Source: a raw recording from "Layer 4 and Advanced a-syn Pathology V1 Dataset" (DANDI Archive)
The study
Alpha-synuclein preformed fibrils (PFFs), which seed Lewy-like aggregates, were injected into mouse primary visual cortex (V1). Neuronal calcium was imaged in living mice, in layer 4 at 3-6 months after injection and in another line at a later stage.

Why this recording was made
It is one of many runs, spontaneous or with visual stimulation, collected to follow V1 activity; it was not chosen for what it shows. This is a spontaneous run at 6 months in a Scnn1a-Cre:GCaMP8s mouse; whether it received fibrils or was a control is not stated. Two-photon GCaMP8s, mainly in layer 4 excitatory neurons, brightens when they fire and does not label aggregates. Left: fluorescence, fixed contrast. Right: same field, dF/F above each pixel's 30th percentile in this clip, 0% (black) to +92% (white); drops below baseline are not shown, fine speckle is noise and embossed edges are motion. The clip covers 59.6 s of a longer run (raw frames 1784-2383 of 3000, 10 Hz), 150 frames 0.4 s apart, each averaging 4, so brief events are blunted. Frames were rigidly aligned and smoothed; bleaching was not corrected. No scale; orientation uncertain.

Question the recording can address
Which cells change in calcium signal during this minute, when, and how are the changes distributed across cells and time?

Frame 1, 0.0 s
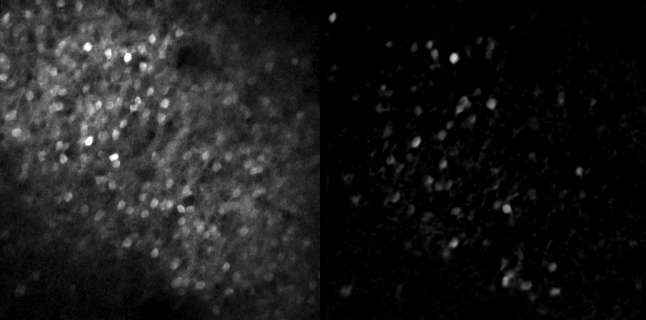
Layer 4 excitatory neurons of mouse visual cortex form the main labelled population here, packed as small round somata in a haze of GCaMP8s-bearing neurites. These cells normally receive thalamic input from the eye and pass it, with strong local recurrent excitation, to the upper layers. When a neuron spikes, calcium enters through voltage-gated channels, binds the sensor and brightens it; pumps then clear the calcium, so a signal that persists over several of these 0.4 s frames suggests repeated firing. Without a visual stimulus protocol, the run tests how ongoing activity is shared among cells. Fibril seeding could alter excitability or synapses, but this animal's treatment is unstated and aggregates are unlabelled.

The network is already active as the clip opens: a scattered minority of somata sit clearly above their own baselines, a few strongly and many weakly, with quiet neighbours between them. Resting brightness is a poor guide to this, since some of the brightest somata show little dF/F, probably reflecting more sensor, higher resting calcium or steady firing absorbed into the baseline. The dark round gap among the cells is probably a blood vessel. One frame cannot say whether the elevated cells are rising or decaying, or whether they fired together.

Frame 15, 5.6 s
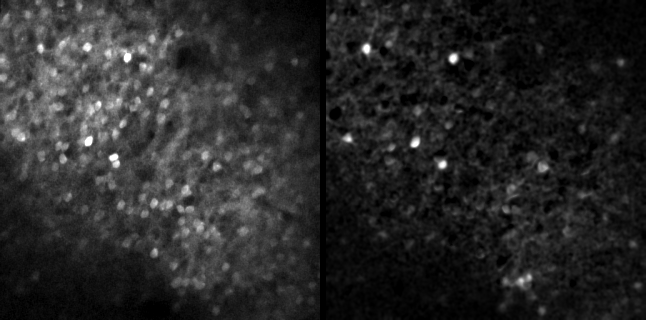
The layer 4 population moves from broad, weak elevation to a sparser pattern, with a few neurons carrying most of the strong somatic signal. Most weakly elevated somata fade by 2.0 s, which could be calcium clearing after earlier firing. Three strong cells instead stay high or climb through 5.6 s, so they probably fire repeatedly. Another fades after about 3 s, and two quiet cells in the dense tissue away from the vessel become strong by 5.6 s, so turnover is staggered. A row of neighbouring somata at the lower margin brightens between 2.8 and 4.0 s, its members peaking one after another, and is still raised at 5.6 s, perhaps through shared input.

Between 2.4 and 2.8 s the neuropil also brightens across the field, eases by 4.4 s and rises again at 5.6 s. Quiet somata stay near their own baselines and so stand out as dark holes. Neuropil calcium signals chiefly pool activity in many axons and dendrites (PMC5519560), perhaps here with a change in arousal. The tissue moves only slightly sideways at the first rise, and resting somata neither dim nor lose contrast, so a focus change is unlikely to have created it.

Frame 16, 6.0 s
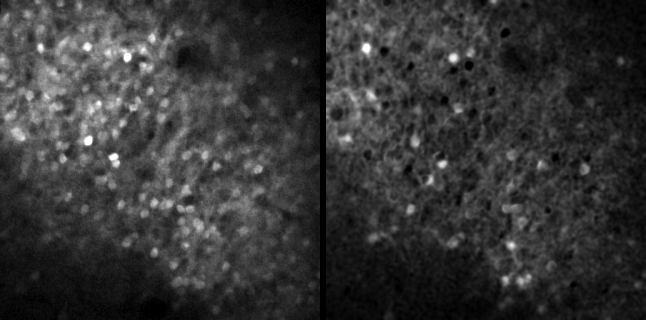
The shared neuropil signal jumps within one 0.4 s step, while activity in individual somata stays sparse. Mesh-like dF/F rises between the cells across most of the labelled tissue, to about a quarter above baseline, most strongly where labelling is dense, and many somata remain as dark holes. A burst of synchronous input, summed over many dendrites and axons, could do this without most local cell bodies firing. The vessel stays low, which argues against a uniform rise in background light. Quiet somata are dark only against the brighter neuropil: almost none falls below its own resting level, as they would if the focal plane had shifted. A focus shift is therefore unlikely to explain the surge, although crescent-shaped edges on several somata show slight sideways movement.

Among the strong neurons, one holds its signal, while others dim to different degrees, one of them sharply. Calcium clearing after firing slows is the simplest explanation. Several other somata brighten, including some toward the lower margin, where part of the earlier row remains elevated. The crescent-shaped ones are weak evidence of spiking.

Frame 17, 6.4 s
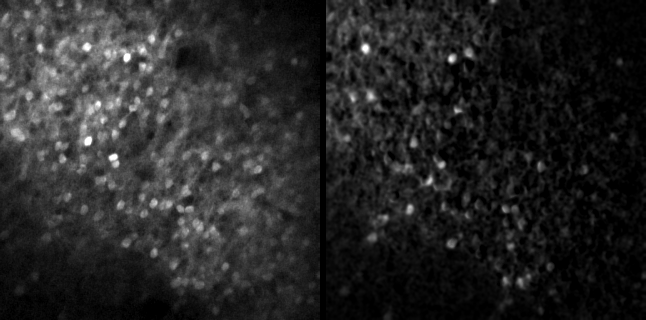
The shared neuropil signal falls almost as abruptly as it rose, exposing a small set of neurons whose calcium outlasts it. Within 0.4 s the mesh between somata falls close to baseline across the middle, far side and lower field, but keeps about half its strength in the densely labelled tissue beside the vessel. GCaMP8s decays fast enough to follow much of such a drop after a brief synchronous volley. The tissue slides slightly sideways at this step, which explains the streaked texture and persisting crescents. Resting somata keep their brightness and contrast through rise and fall, however, so this is no return from a different depth, and the synaptic reading of the 6.0 s surge stands.

Individual cells diverge. Several strong somata in the dense region stay high, which fits continued firing or calcium still clearing, and a neighbour of one brightens. In the lower half, one compact soma brightens while another fades sharply, as does one on the far side; the bottom row also dims. These opposite changes are hard to explain by a uniform brightness shift alone, though uneven sideways movement could mimic some.

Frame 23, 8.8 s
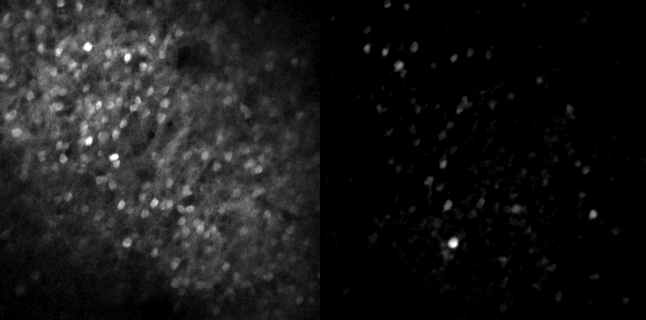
The layer 4 network goes through another shared rise and then settles into sparse activity, so the drop at 6.4 s was only a pause. Neuropil recovers from 6.8 s, peaks near 7.6 s and falls to or below baseline by 8.8 s. Somata join in sequence: one in the lower row and a pair on the far side brighten by 7.2 s, two row neighbours by 7.6 s, and a cluster in the dense region from 7.6 to 8.4 s. Another lower soma, strong from 8.0 s, remains high at 8.8 s while most others fade. Shared input with different delays or firing durations across cells would fit.

Many of these late responses fill compact somata and outlast the neuropil signal, making them better evidence of spiking than the earlier crescents. One cluster neuron brightens along with an oblique process, probably its dendrite. Embossed edges at 7.2 s mean tissue movement may still contribute to the early rise, and to one upper soma's dip between 6.4 and 7.6 s.

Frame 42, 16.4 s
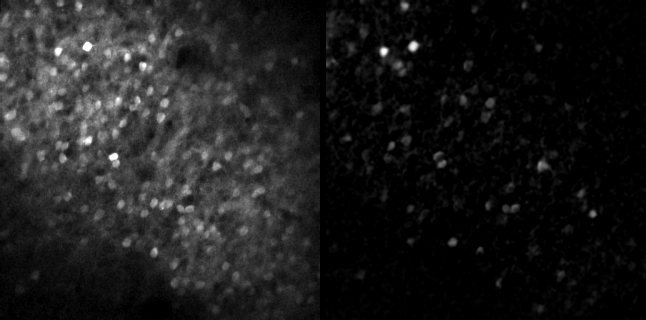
The layer 4 population now expresses most of its strong activity through a few persistent neurons, which take over from one another at different times. The lower soma that outlasted the last shared rise stays bright through 14.8 s, then falls to a modest signal by 16.4 s. GCaMP8s should largely decay within a second or two of firing stopping, so more than six seconds of elevation probably means repeated spiking. A far-side neuron strengthens by 11.2 s and fades after 14.8 s. In the dense upper group, one neuron is strong by 10.0 s, weakens by 15.2 s and rebounds at 16.4 s, while its neighbour jumps between 13.2 and 13.6 s. Their different timing argues against one shared drive setting both cells' output.

Neuropil rises are weaker than before and mostly regional, appearing toward the lower far side at 10.0 s and in the dense tissue at 11.2 and 14.0 s, before a modest rise at 14.8 s that reaches the whole field. Local input followed by more widely shared input could explain this. The tissue is unusually steady during the regional rises, so movement is an unlikely cause.

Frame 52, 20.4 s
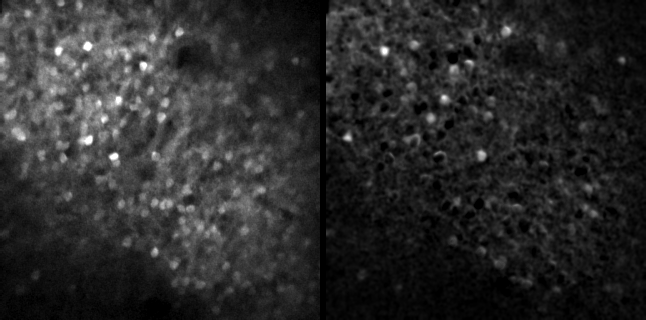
The layer 4 network returns to a field-wide neuropil rise after about three seconds of sparse firing. From 17.2 to 19.6 s single neurons change on their own schedules. In the dense upper group, one holds its strong signal throughout, probably by firing repeatedly, while its neighbour dims gradually. A small cluster in the dense tissue is raised from 17.2 to 18.4 s, then weakens. Two other somata strengthen by 19.2 s and a third by 19.6 s, before the largest neuropil change, and all stay bright at 20.4 s.

Between 19.6 and 20.4 s the mesh between cells brightens widely, as at 6.0 s, and a soma beside the vessel and another in the dense region join in. Synchronous input could recruit these cells and fill the neuropil. The tissue shifts slightly sideways, giving some somata crescent edges and a smeared outline. The many dark holes, however, are somata staying near their own resting level amid brighter neuropil; almost none dims, so loss of focus is unlikely to account for much of the surge.

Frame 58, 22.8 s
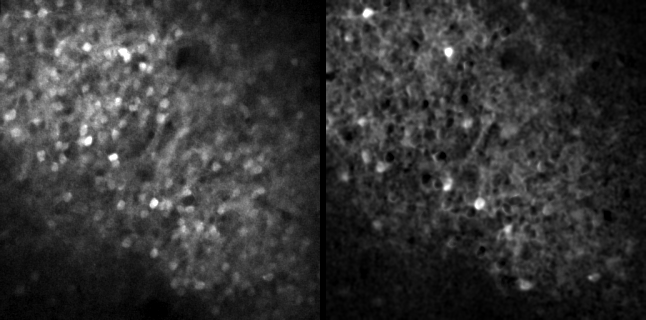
The layer 4 network pauses and then surges again within about two seconds, with a largely different set of strong neurons. The neuropil signal collapses by 21.2 s, but several somata active at 20.4 s outlast it: one in the dense upper group and one near mid-field remain raised at 21.2 s and fade by 22.0 s, as expected if firing slows and calcium clears.

Replacements arrive at different times. A lower soma flares at 21.6 s. A neuron near the vessel becomes strong by 22.0 s and stays so through 22.8 s while the neuropil around it changes, so it probably spikes repeatedly. A soma lower in the dense tissue brightens at 22.0 s, dips and rebounds at 22.8 s, when a lower-row neuron and one at the upper edge jump within a single step.

Neuropil returns in the dense tissue at 21.6 s and across the field by 22.0 s, holds, and then roughly doubles at the 22.8 s step, consistent with sustained input capped by a synchronous volley. Embossing at 20.8 s and a small sideways shift at 22.8 s distort soma edges, but resting somata brighten slightly at 22.8 s instead of dimming, so movement explains little of this rise.

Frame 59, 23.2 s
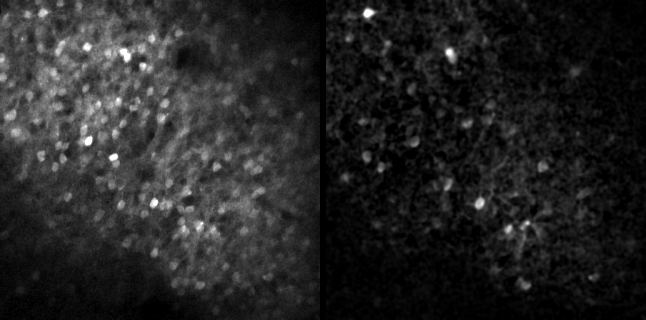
The layer 4 network's second surge falls steeply within one 0.4 s step, leaving a sparse set of neurons whose calcium outlasts the shared neuropil signal. The mesh between cells loses more than half its strength across the field, and about two-thirds in the dense tissue, without yet reaching baseline. The end of a brief volley could do this. The dark somatic holes largely disappear because the neuropil around them dims; resting somata do not brighten as they would if the tissue were coming back into focus.

The neurons at the upper edge and near the vessel stay strong, and the latter's signal now extends into what looks like an abutting soma, which may have joined it. A lower soma in the dense tissue fades to a modest signal. Other somata there, and one on the far side, stand out weakly above the quieter neuropil.

In the lower row, two somata near the already active one stand out, one of them newly, with fine processes radiating around them. These are probably dendrites, filled with calcium by back-propagating spikes or strong synaptic input, which makes this response more convincing than a crescent-shaped edge.

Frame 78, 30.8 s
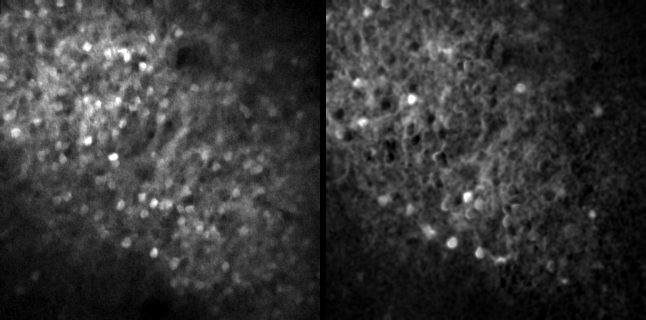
The layer 4 network goes through an interrupted lull, then builds into its largest shared rise so far. Neuropil is at or below baseline almost everywhere at 23.6-24.0 s, returns weakly in the dense tissue at 24.4-25.2 s, and is low again apart from a flicker at 26.4 s, probably because synchronous input pauses. The lower-row soma active at 23.2 s stays raised and is joined by an abutting neighbour by 24.8 s. That neighbour is still raised at 28.4 s, so firing probably persists in a few cells without shared drive.

Recovery begins in individual neurons near the vessel, on the far side and at the lower margin, which strengthen by 28.4 s. Neuropil rises first on the far side at 28.0-28.4 s, then in the dense tissue at 29.2 s and widely by 30.0 s. By 30.8 s a new set is strong: three in the dense tissue, one in the lower row, and another beside the lower-margin neuron, which had dimmed and rebounded.

This build-up fits progressive recruitment. At 30.0 s the neuropil is already high while the tissue is almost still and sharply imaged, which is good evidence for real shared input; slight sideways movement distorts edges at 29.6 and 30.8 s.

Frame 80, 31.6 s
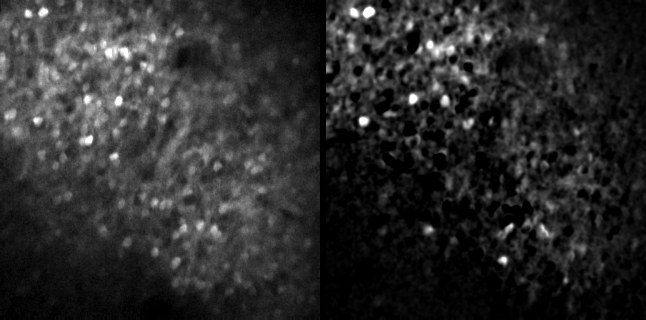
The layer 4 network's shared signal breaks up region by region, but tissue movement now dominates the picture. Neuropil barely changes at 31.2 s. By 31.6 s it is near or below baseline through the middle and lower near side, but still raised toward the upper edge and vessel. Input persisting only there could explain this. Unlike the earlier collapses, though, this one comes with real blur, and about one resting soma in five dims well below its own baseline, so a shift away from the usual focal plane probably drives much of the loss.

An upper-edge neuron jumps by 31.2 s and its neighbour by 31.6 s. In the dense tissue, one soma holds its strong signal, a second strengthens and a third joins at 31.2 s and grows. These compact responses could be repeated spiking, but cells at a slightly different depth coming into view would look the same. The strong lower-row soma vanishes within one step, faster than clearance alone would easily explain. Two lower-margin neurons fade in turn as a neighbour brightens.

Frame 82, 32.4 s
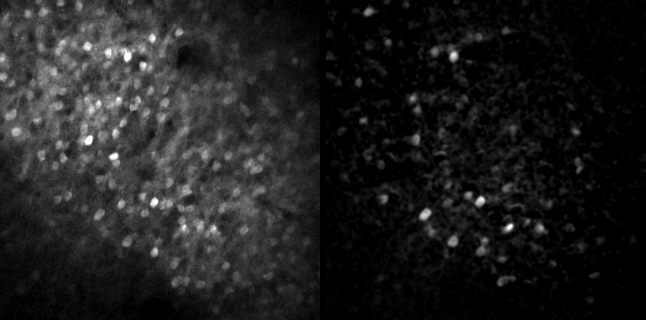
The layer 4 network drops out of its shared rise between 32.0 and 32.4 s, when the neuropil reaches baseline almost everywhere. The tissue comes back to its usual plane one step earlier: by 32.0 s blur clears and the dimmed somata recover, while moderate neuropil remains. The final fall therefore happens in stable, sharp tissue and probably reflects fading synchronous input.

The strong dense-tissue neurons and one of the upper-edge pair lose most of their signal as the plane returns, leaving weak residues in only some; the other upper-edge neuron falls by stages to a moderate level. Rapid calcium clearance alone is unlikely to stop so many together, so their growth during the shift was probably due largely to movement, perhaps exposing cells at another depth.

Several lower-half somata, including two strong ones above the lower row, become compact and bright by 32.0 s and remain so at 32.4 s. They may have been firing unseen during the shift. One dense-tissue neuron near the vessel instead strengthens as neuropil falls further, making it a better candidate for ongoing spiking.

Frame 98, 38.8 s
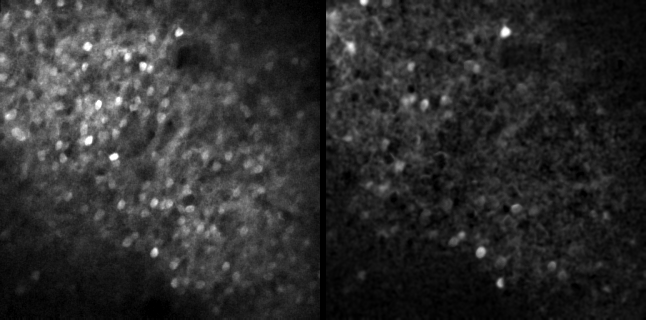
The layer 4 network sinks into a lull about as deep as the one at 24.0 s, then rebuilds activity that is shared in the neuropil but staggered across neurons. At 33.6 s the neuropil is at or below baseline almost everywhere and the strong somata of 32.4 s have dimmed, as expected if synchronous input pauses and calcium clears. Somata and neuropil dim together, with no loss of sharpness to suggest another depth.

A lower-row neuron strengthens by 34.4 s, before the neuropil returns broadly by 35.6 s. It stays raised through 38.8 s with one dip; a neuron beside the vessel is strong from 35.6 s onward, so both probably fire repeatedly. In the dense tissue, an adjacent pair grows through 37.6 s and a nearby soma joins while neuropil weakens around them, making local spiking more convincing. By 38.8 s they dim, another neuron between them brightens and neuropil rises again, mainly in the dense tissue. Embossing at 35.6 s shows slight sideways movement, but almost no resting soma dims, so the first rise is probably mostly neuronal.

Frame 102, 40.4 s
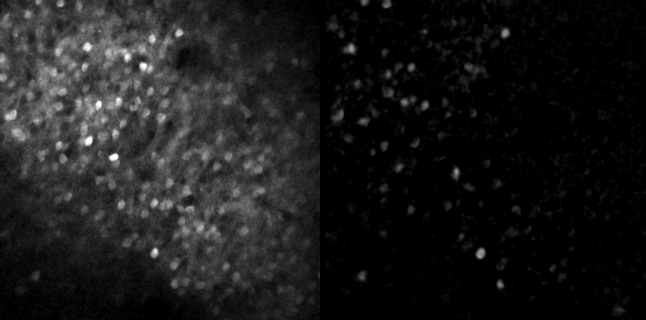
The layer 4 network's shared signal drops to baseline in two phases, leaving a scatter of neurons whose calcium outlasts the neuropil. Neuropil weakens over about a second, first on the far side and last in the dense tissue, where it rebounds partly at 39.6 s, then falls to or below baseline almost everywhere in the final 0.4 s. Waning shared input fits the slow phase. The abrupt step happens with the tissue almost still and its structure unchanged, so a synchronous end to the remaining input is more likely than a change of focus.

Many dense-tissue somata stay modestly raised, perhaps because cell bodies, with less surface for their volume than thin neurites, clear calcium more slowly, or because some still fire. Individual timing persists: an adjacent pair rebounds at 39.6 s and then dims, a nearby soma jumps at 40.0 s and falls back, and a mid-field neuron appears at 40.0 s and strengthens as its surroundings darken, the best evidence here for new spiking. The strong lower-row neuron barely changes, so it probably keeps firing, while the one beside the vessel declines.

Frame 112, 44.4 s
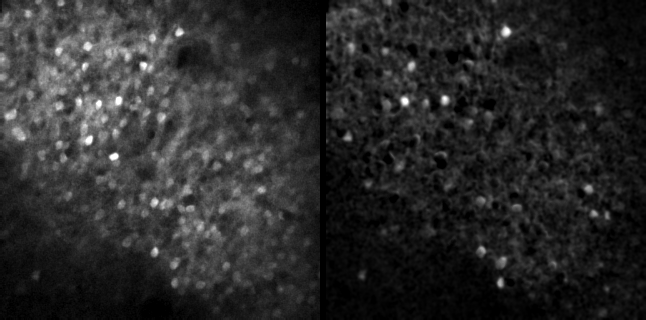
The layer 4 network goes through two shared rises separated by a lull, while a few dense-tissue neurons keep their own timing across both. Neuropil returns moderately by 40.8 s, peaks near 42.0 s and is near baseline again by 43.2 s. The tissue is nearly still for most of this, so the rise is good evidence for synaptic input. Two neighbouring somata strengthen with it; the stronger declines through the lull and rebounds by 44.4 s. A third beside them climbs by 42.4 s and stays strong through the lull, outlasting expected calcium clearance, so it probably keeps spiking. The neuron beside the vessel rises, dips and rises again with the neuropil, perhaps because it is more closely tied to shared drive.

The mid-field response of 40.4 s fades within about a second, and the strong lower-row neuron weakens. At 44.0-44.4 s neuropil climbs everywhere and three far-side somata stand out. Crescents show a sideways shift, but the dark somatic holes are cells staying near baseline amid brighter neuropil, with almost none dimming, so movement distorts edges in this second rise more than it creates the signal.

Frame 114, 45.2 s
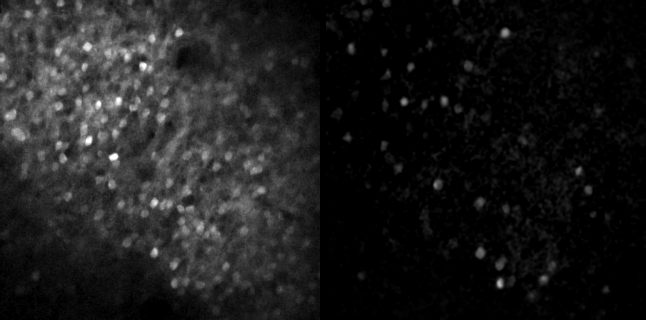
The layer 4 network's second rise ends within 0.8 s, leaving many weakly raised neurons and few strong ones. The sequence is informative: by 44.8 s the sideways shift has eased while the neuropil is still broadly raised, so the signal was probably real synchronous input. Neuropil then collapses by 45.2 s to or below baseline through the dense tissue, with a faint residue on the lower far side. The tissue is almost motionless at this point and its resting contrast does not improve, so movement is unlikely to explain the drop.

The two strong dense-tissue neurons and the one beside the vessel dim in steps but outlast the neuropil, as expected if firing slows and calcium clears. Two of the three far-side somata fade by 44.8 s while the third holds. The strongest lower-margin neuron stays bright, so it may still be spiking. A mid-field soma and another on the far side become compact and raised at 45.2 s, probably through new firing.

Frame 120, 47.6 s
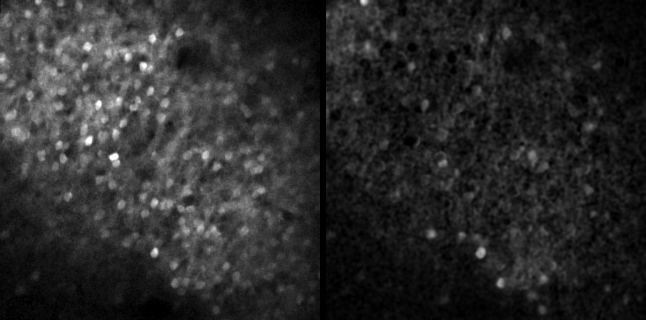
The layer 4 network sinks to its quietest point of this interval at 46.0 s, then rebuilds a shared rise over more than a second, with individual neurons leading. Neuropil is almost absent at 46.0 s and most of the somata left from the last surge fade, as expected if shared input pauses and calcium clears. The soma just above the lower margin, the lower-row neuron that has been raised since about 34 s, strengthens a little at 45.6 s and stays bright through 47.6 s. More than ten seconds of elevation across lulls and surges is far longer than calcium clearance, so it probably fires repeatedly whatever the surrounding drive.

By 46.8 s a far-side soma strengthens and faint neuropil returns at the upper edge of the dense tissue. At 47.2 s the neuropil spreads and a mid-to-far-side neuron jumps; it then dims as its neighbour brightens, a swap that a shared brightness change cannot explain. A near-side lower soma grows through 47.6 s.

The staged onset fits progressive recruitment. The tissue is at its steadiest from 46.4 to 47.2 s and moves little at 47.6 s, and no resting soma dims, so the rise is unlikely to come from a focus shift.

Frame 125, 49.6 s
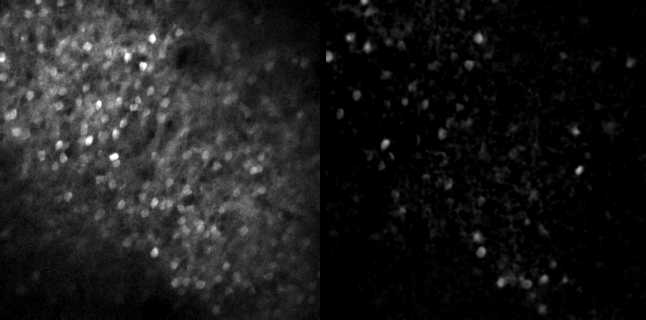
The layer 4 network's shared rise peaks near 48.4 s, mainly in the dense tissue, then gives way to its widest scatter of compact, strong somata in this interval. One dense-tissue neuron leads at 48.4 s. By 48.8 s a mid-field neuron, one beside the vessel and two on the far side are also strong, while the neuropil is already easing. Neurons reaching threshold late in a synchronous input would produce this order. Resting structure is equally sharp at both times, so refocusing does not explain the new responses.

Neuropil then falls over 0.8 s to near or below baseline. The mid-field soma fades to a weak residue by 49.6 s, consistent with calcium clearing after a brief burst. The leading dense-tissue neuron and one far-side neuron decline less, perhaps through longer firing. The soma just above the lower margin dims but persists throughout, as it has since about 34 s, supporting repeated spiking independent of the shared rises.

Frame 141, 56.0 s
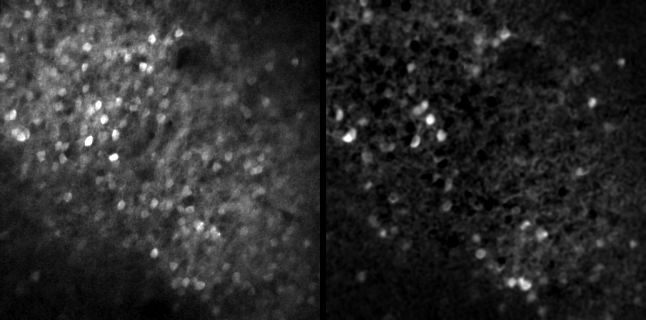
The layer 4 network falls into its deepest lull of the clip at 50.4 s, when neuropil lies about a tenth below baseline and most somata dim with it, then recovers region by region. One far-side neuron active since 48.8 s brightens further and stays strong to about 52 s before slowly declining, so it probably spikes repeatedly without shared drive. The soma just above the lower margin also stays above its surroundings in the lull, then fades by 51.2 s, ending its long elevation as neuropil returns nearby.

Neuropil returns first in the lower field at 51.2-51.6 s, then in the upper dense tissue by 52.0-52.8 s as the lower field quiets. Separate local inputs could do this, though streaked, embossed somata through 55.6 s point to a sustained sideways displacement.

In the dense tissue, one soma is strong at 52.8-54.0 s and fades as its neighbour climbs; a central pair grows and an adjacent neuron joins by 54.0 s. This opposite, gradual timing favours local spiking. At 56.0 s neuropil rises broadly and two more central somata strengthen. Few somata dim as it does so, which favours shared input over a focus shift.

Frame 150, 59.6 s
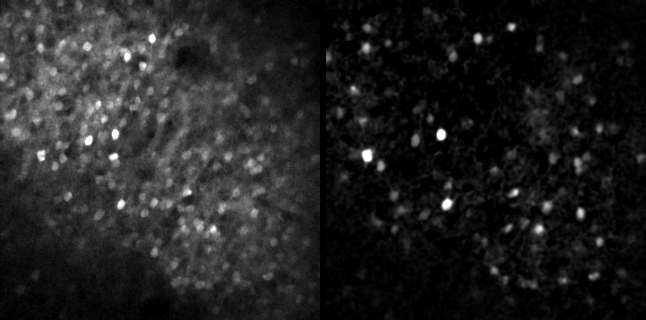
The layer 4 network completes one last shared rise and ends the clip with a few neurons carrying most of the strong signal. Neuropil is raised broadly through 57.6 s and mostly gone from the upper dense tissue by 58.4 s, but persists in the lower field and far side to 59.2 s and only weakly at 59.6 s. Smeared somata and widespread dimming at 56.8 s show strong movement, still distorting the tissue at 57.2 s; by 57.6 s the image is sharp again while neuropil remains high, so synchronous input is likely.

In the central dense tissue, one soma peaks near 57.2 s and then fades, while its neighbour, bright at 56.4 s and weaker during the movement, climbs and stays strong to the end. Their later opposite trends favour local spiking. Many lower-half somata become compact by 58.4 s and mostly weaken later, whereas a near-side soma and a mid-field one strengthen by 59.2 s and persist. The tissue is displaced again at 58.4-59.2 s and some resting somata dim, but these two stay bright as it settles at 59.6 s, probably by firing repeatedly.

Across the minute, shared neuropil surges thus recur with changing, staggered sets of active neurons. With treatment unstated, this pattern cannot be linked to fibrils.

